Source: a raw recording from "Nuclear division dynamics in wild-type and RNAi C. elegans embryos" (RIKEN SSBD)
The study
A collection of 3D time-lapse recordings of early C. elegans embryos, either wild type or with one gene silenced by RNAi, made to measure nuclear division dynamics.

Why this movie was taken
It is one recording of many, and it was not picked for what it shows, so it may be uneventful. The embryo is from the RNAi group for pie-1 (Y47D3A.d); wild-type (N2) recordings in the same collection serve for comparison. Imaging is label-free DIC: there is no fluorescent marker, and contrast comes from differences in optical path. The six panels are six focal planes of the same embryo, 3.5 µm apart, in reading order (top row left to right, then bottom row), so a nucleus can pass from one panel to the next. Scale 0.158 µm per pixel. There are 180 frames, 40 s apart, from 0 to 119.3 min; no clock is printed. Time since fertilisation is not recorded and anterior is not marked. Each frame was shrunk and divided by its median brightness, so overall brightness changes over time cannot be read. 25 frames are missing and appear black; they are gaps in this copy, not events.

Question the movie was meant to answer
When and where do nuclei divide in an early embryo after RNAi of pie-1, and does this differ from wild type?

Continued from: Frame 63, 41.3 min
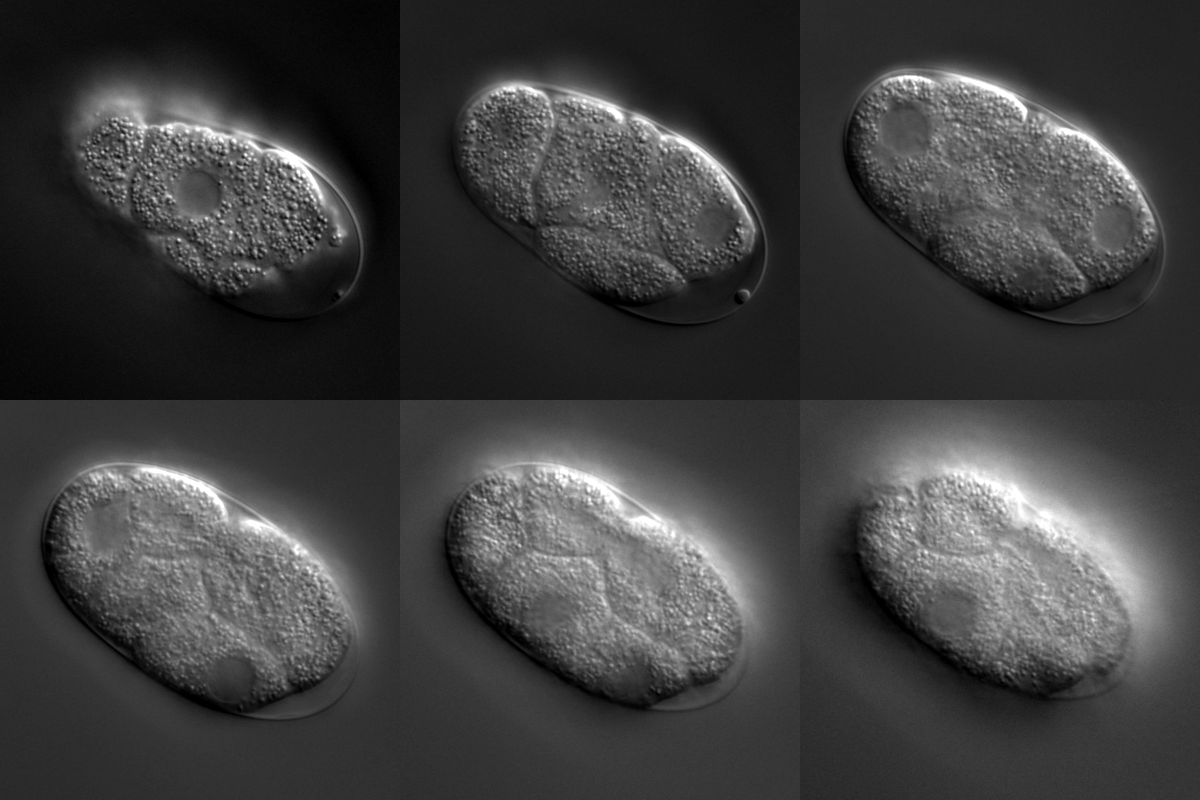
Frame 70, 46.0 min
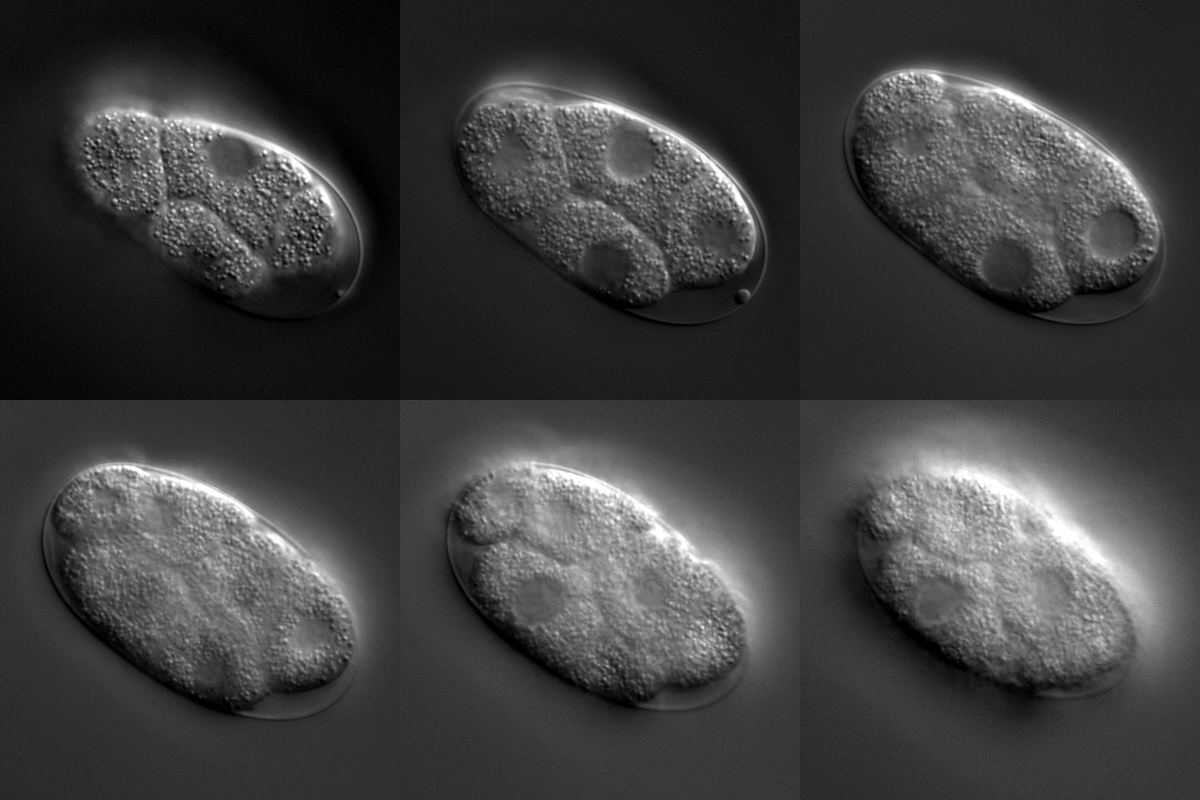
P2 has divided, the step that separates the germline daughter P3 from somatic C, taking the embryo to eight cells. P2's nucleus was still intact at 42 min and gone by 44 min, trailing EMS by roughly four minutes. A cleft at 44.7 min then isolated a rounded posterior cell in the deeper planes. It looks smaller than its sister in the first planes, so they are probably P3 and C. Clear nuclear areas are re-forming in both. P3 lies next to E, as in wild type, where reversed P2 polarity keeps the germline beside the gut lineage. Unequal cleavage seems intact, but does not show that P3's germline fate is protected.

EMS has also finished dividing: a partition was clear by 42.7 min, and E and MS now have nuclei.

The AB nuclei remain intact, but one ABa daughter's has risen about two planes while the shallow ABp daughter's swung toward the E/MS flank. This suggests another roll in the same sense as before, probably with some cell rearrangement.

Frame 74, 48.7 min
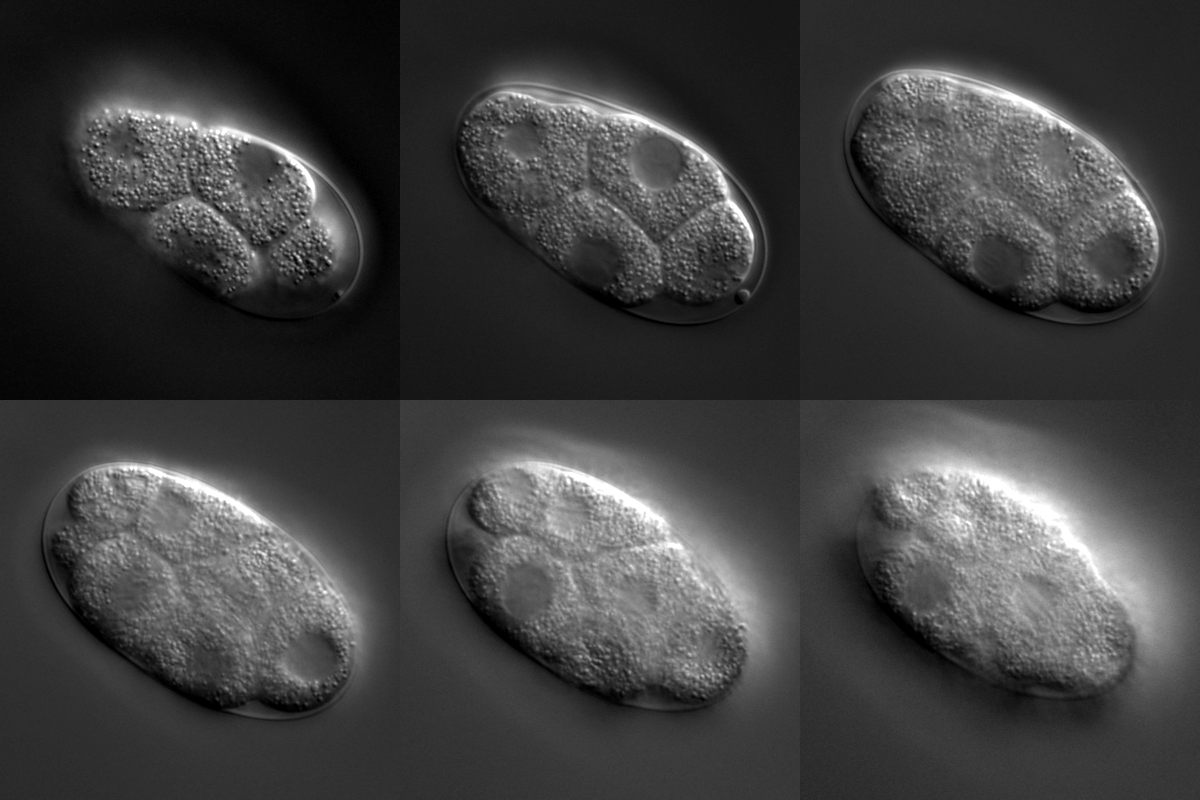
The four AB granddaughters are rounding up, probably for their next mitosis, while the newborn P2 daughters settle into interphase. The three AB cells in the shallow planes now bulge: their shared borders have become sharp and fairly straight, and a notch has opened at the outer surface between the shallow ABp daughter and its anterior neighbour. Rising cortical tension probably drives this, as suggested before the last AB division. All four AB nuclei are still present, so envelope breakdown has not clearly begun. Some edges look softer, but nuclei changing depth could also cause that. The last AB breakdown was about 14 min ago, so the timing fits.

C's nucleus is now a distinct disc and has moved shallower. C's border with the shallow ABp daughter has advanced anteriorly, so C probably spread as that neighbour drew in. P3 also has a clear nucleus, and E and MS remain in interphase beneath a sharper border with the deep AB cell.

Both P2 daughters are too early in their cycle for a pie-1 timing effect to show.

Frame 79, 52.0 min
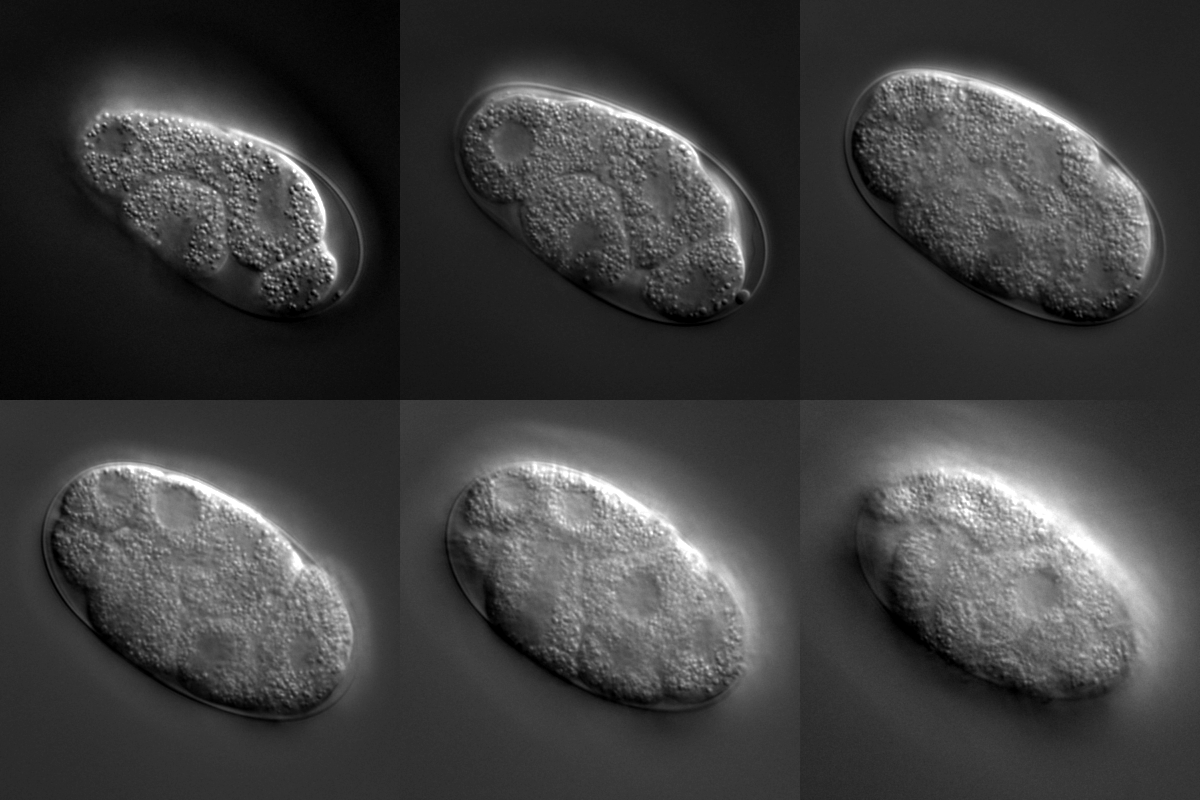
All four AB granddaughters have entered mitosis nearly together, while E, MS, C and P3 keep intact nuclei, so the next AB round will take the embryo from eight cells to twelve. The AB nuclei softened from about 49.3 min and lost their discs between roughly 50 and 52 min, some 16 min after the previous AB breakdown. That confirms the rounding at 48.7 min as preparation for mitosis.

Between 50.7 and 52 min the shallow ABp daughter pushed a broad lobe between the two ABa daughters, and the more posterior of these became domed. Rounding tension and lengthening spindles probably cause this together, though a small roll could contribute. Granule-poor zones, probably spindle poles, lie in the first two planes of the shallow cells, with a fainter one deeper in the domed cell, so that spindle may be tilted in depth. No AB furrow is certain yet; the outer-flank notches could be cell borders.

C's nucleus remains round, so C is not cycling with AB. Nothing yet indicates a pie-1 timing change.

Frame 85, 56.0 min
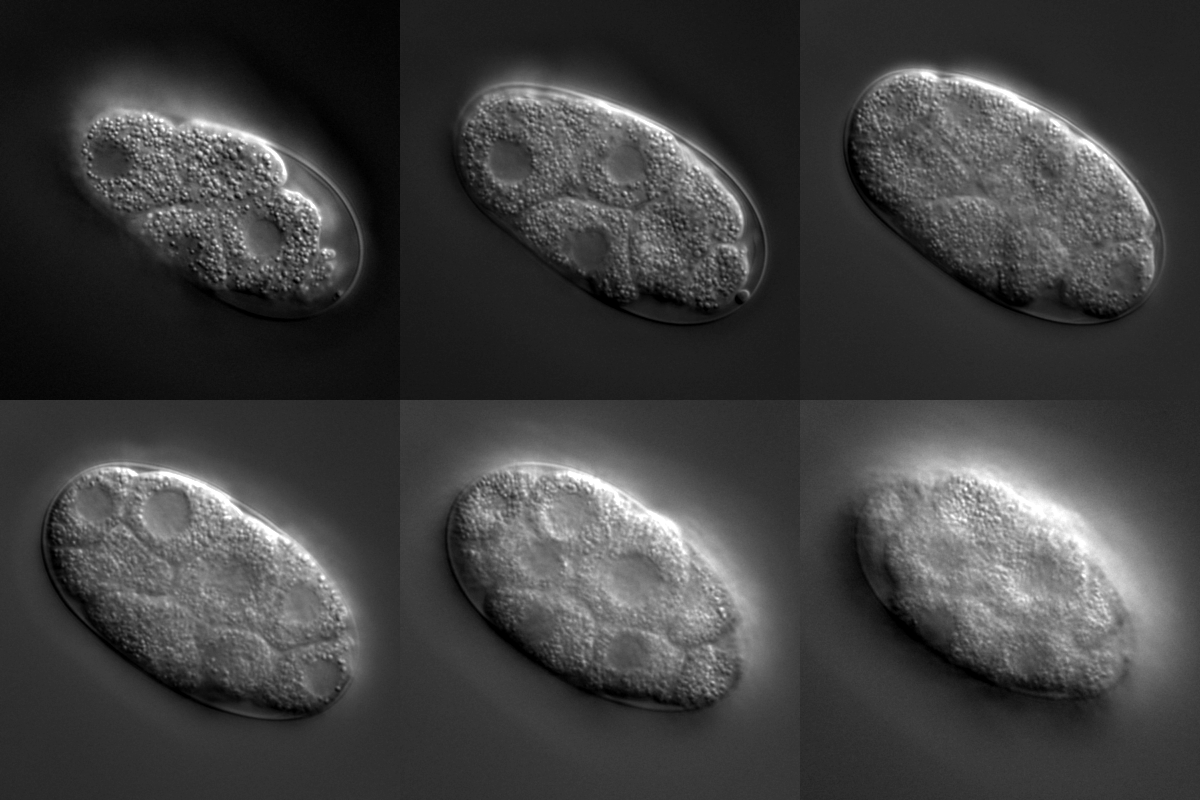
The four AB granddaughters have now finished mitosis and cytokinesis together, taking the embryo from eight cells to probably twelve. The change was fastest between 52 and 53.3 min, when new clefts cut into the outer flank and anterior end and freed rounded cells beside the polar body. The broad shallow lobe was probably one half of a dividing cell, since a cleft now separates it from the flank cell behind. New granule-free nuclei then grew between about 54 and 56 min in shallow and deep AB cells, while their bulging outlines relaxed and flattened together as mitotic tension fell. Not all eight AB nuclei can be traced through these planes.

E, MS, C and P3 kept intact nuclei throughout, so the AB round ran independently. MS's large nucleus has become clearer about a plane shallower, probably through repacking. EMS broke down roughly 16 min ago, so E and MS are likely next to divide. P3 and C are younger, so their delay is not yet informative about pie-1.

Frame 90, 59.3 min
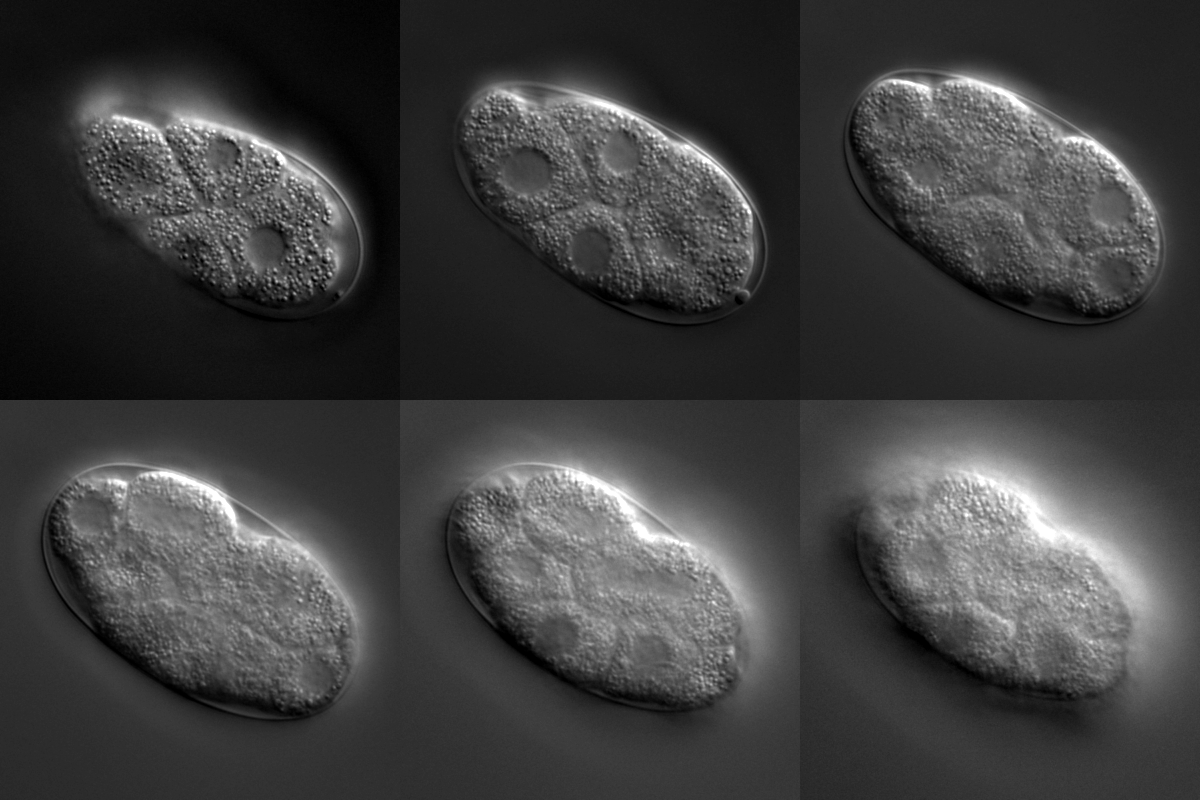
MS and E have entered mitosis nearly together, about 18 min after EMS lost its nucleus, and will take the embryo from about twelve cells to fourteen. Both nuclei still had recognisable outlines at 57.3 min. By 58.7–59.3 min they had given way to diffuse granule-poor zones stretched along the embryo's long axis, probably forming spindles. Which broke down first is unclear. E also rounds up, and deep notches have opened against P3 behind and MS in front, as expected from rising cortical tension. Neither cell shows a furrow across it yet.

The AB descendants stay in interphase and have flattened together near the polar body, keeping the lineages on separate clocks. Two anterior AB nuclei now lie about one plane shallower, probably through repacking.

P3 and C keep intact nuclei. A sharper notch between C and its AB neighbour may mean C is starting to round up. Wild-type P3 divides after C, so an early P3 division would be the informative pie-1 change; none has occurred.

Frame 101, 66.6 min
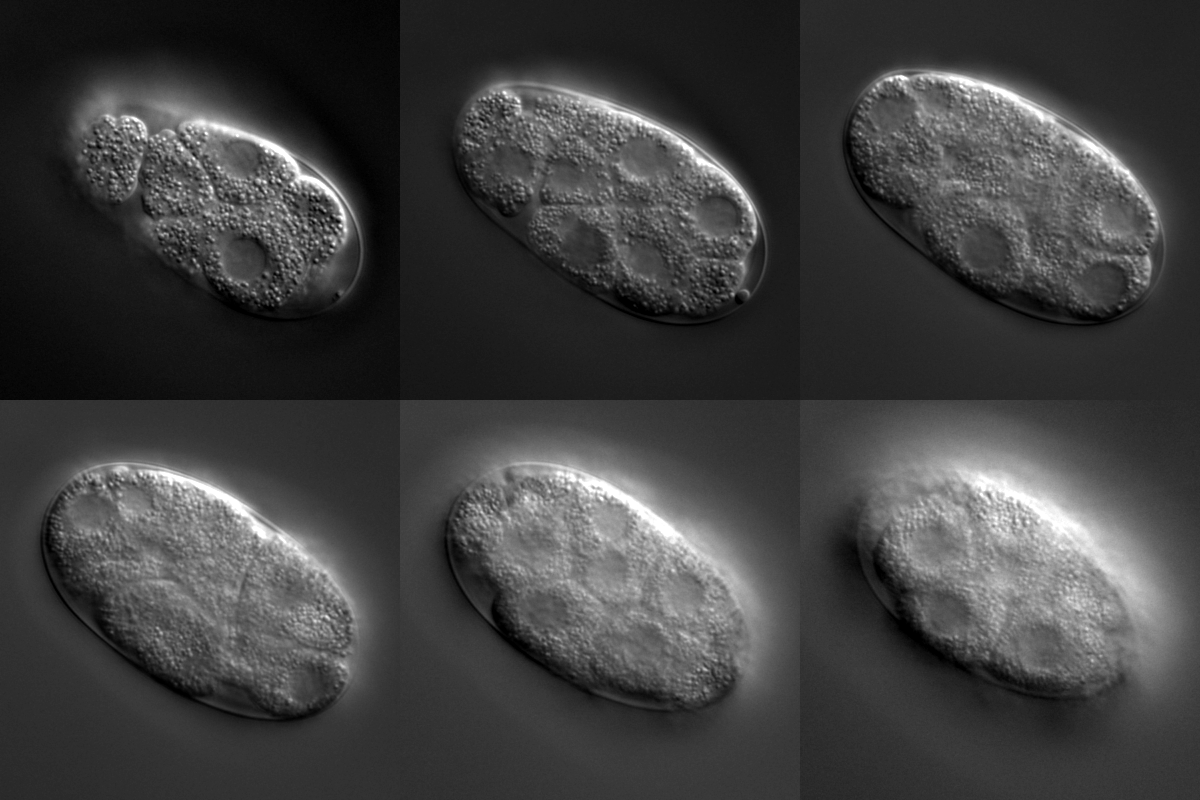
The embryo has gone from about twelve cells to fifteen: E and MS have finished dividing, and C has followed. E's outer bulge was notched by a furrow at 60.6 min; partitions and re-forming nuclei then appeared in the E/MS region around 62–63 min, and that flank relaxed and flattened against its neighbours.

C's nucleus remained until about 62.6 min. By 64 min it had given way to a granule-poor zone stretched along C's long axis, probably the spindle. A cleft at 65.3 min freed a rounded posterior daughter, and both daughters now have nuclei. C's cycle therefore took about 20 min.

P3 apparently keeps its nucleus at the posterior end, so the C-before-P3 order holds, as in wild type. If lost PIE-1 had given these sisters fully MS/E-like timing, a more synchronous division might be expected, but timing cannot establish fate.

The AB cells retain large nuclei, while notches reopening between the anterior ones suggest rounding toward their next mitosis, about 15 min after the last breakdown.

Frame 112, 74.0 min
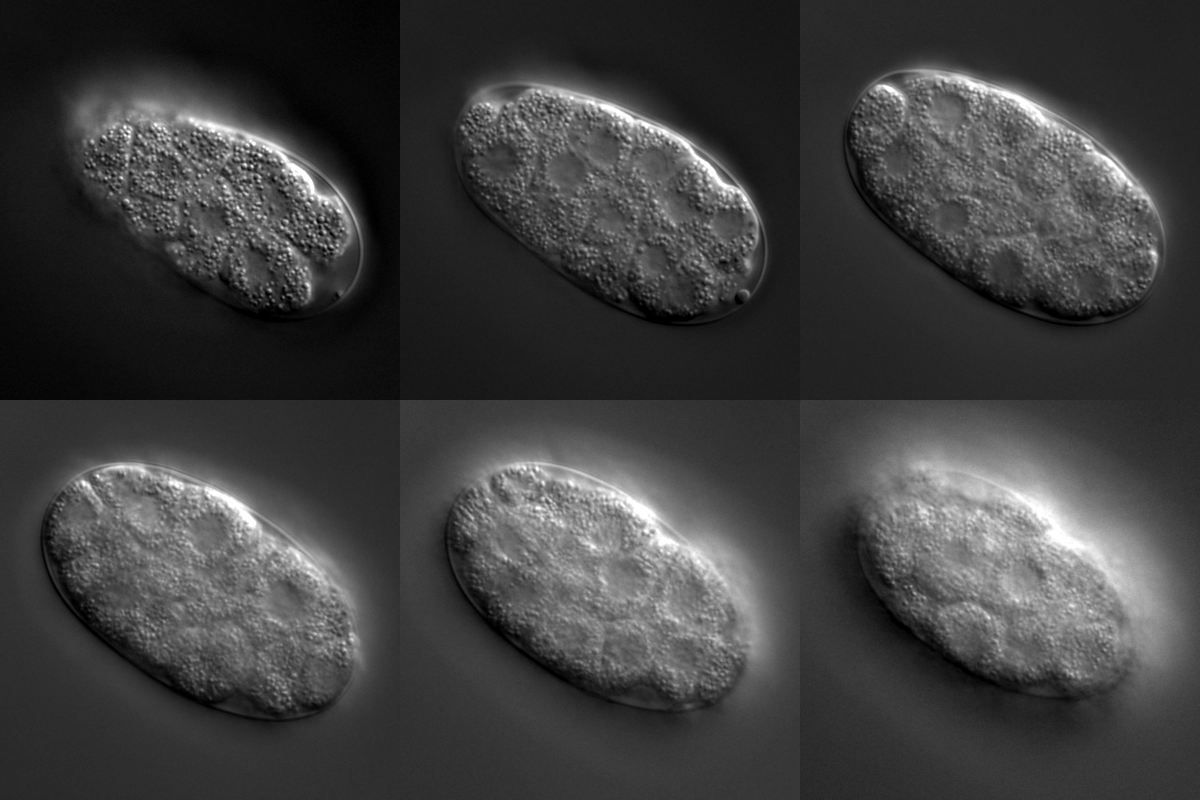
The AB lineage has completed another nearly synchronous division, probably going from eight cells to sixteen, and P3 has divided in the same interval. The shallow anterior AB cells still held sharp nuclei at 68 min. These blurred by 69.3 min and were gone by 70.6 min, while the cells stretched around granule-poor zones, probably spindles. By 71.3 min deep clefts separated rounded daughters, including a small lobe beside the polar body. That lobe then broadened and settled against its neighbours. Granule-free nuclei now appear in many smaller cells, so the daughters are back in interphase. Breakdown came roughly 18 min after the previous AB one, slightly longer than the last cycle.

The P3 nucleus was visible to 68 min, lost its edge over the next two minutes and was gone by 70.6 min. By 72 min a cleft had freed a small, sharply rounded cell at the posterior tip, with another small lobe deeper on the flank over E; these are probably D and P4. P3 therefore divided about six to seven minutes after C. The embryo should now have about 24 cells and keeps wild-type C-before-P3 order, with no clear pie-1 timing defect.

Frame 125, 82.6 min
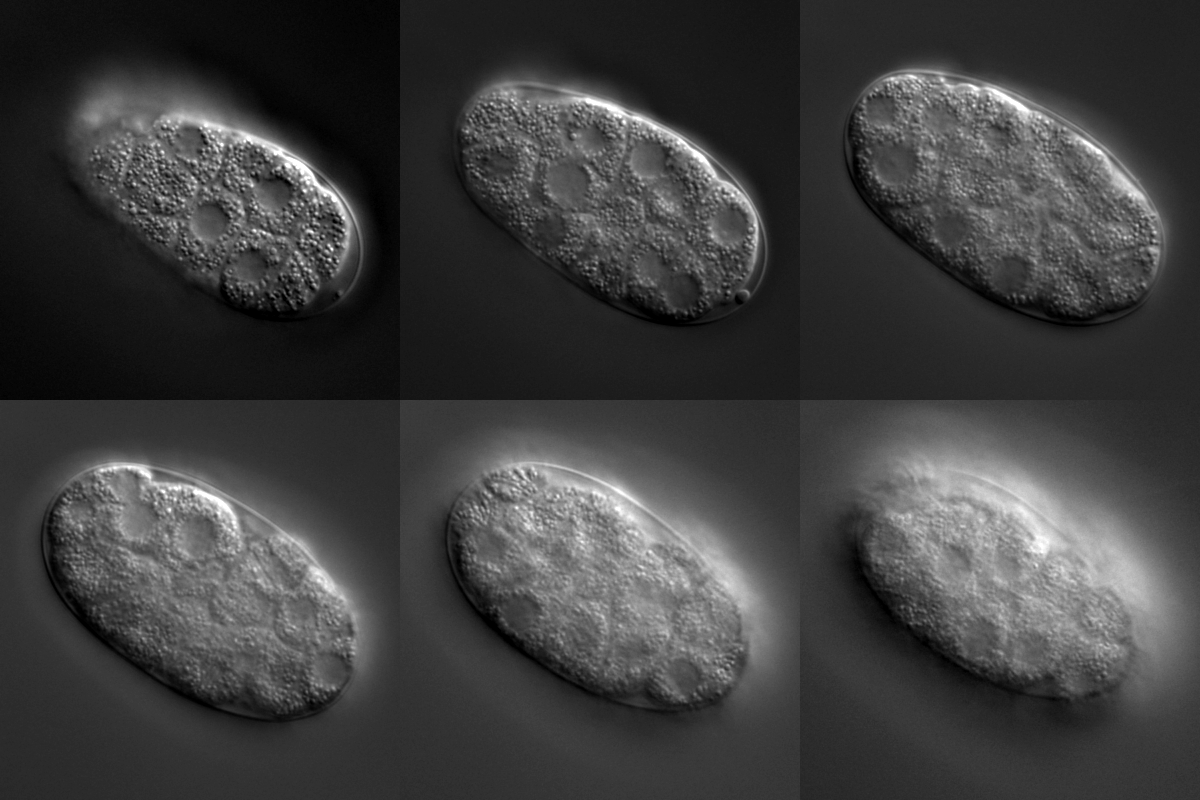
The MS daughters have gone through mitosis and are finishing cytokinesis, while the AB cells sit in interphase and refill their nuclei. AB-derived nuclei in the shallow planes swelled into large, sharp discs, and the domed deep cells flattened against their neighbours by about 80 min. No AB breakdown is evident about 12 min after the last.

The two nuclei in front of the E daughters were sharp to about 78.7 min and lost definition by 80–80.7 min, when a stretched granule-poor zone, probably a spindle, lay in the shallower cell. A furrow notched that cell's surface at 81.3 min, and by 82.6 min separate rounded lobes stand there. The MS daughters thus broke down about 21 min after MS, close to the 22–24 min of their wild-type cycle (PMC4152275). The two E daughters keep intact nuclei, consistent with the longer E cycle of about 40–42 min that accompanies their wild-type ingression. They still bulge at the surface, so internalisation is not evident.

The small posterior cell has lost its sharp rounding and shows a small nucleus, and its sister lies against E at the surface, so both P3 daughters are in interphase. In wild type, P4 then pauses for a long time; an early division would be informative about pie-1.

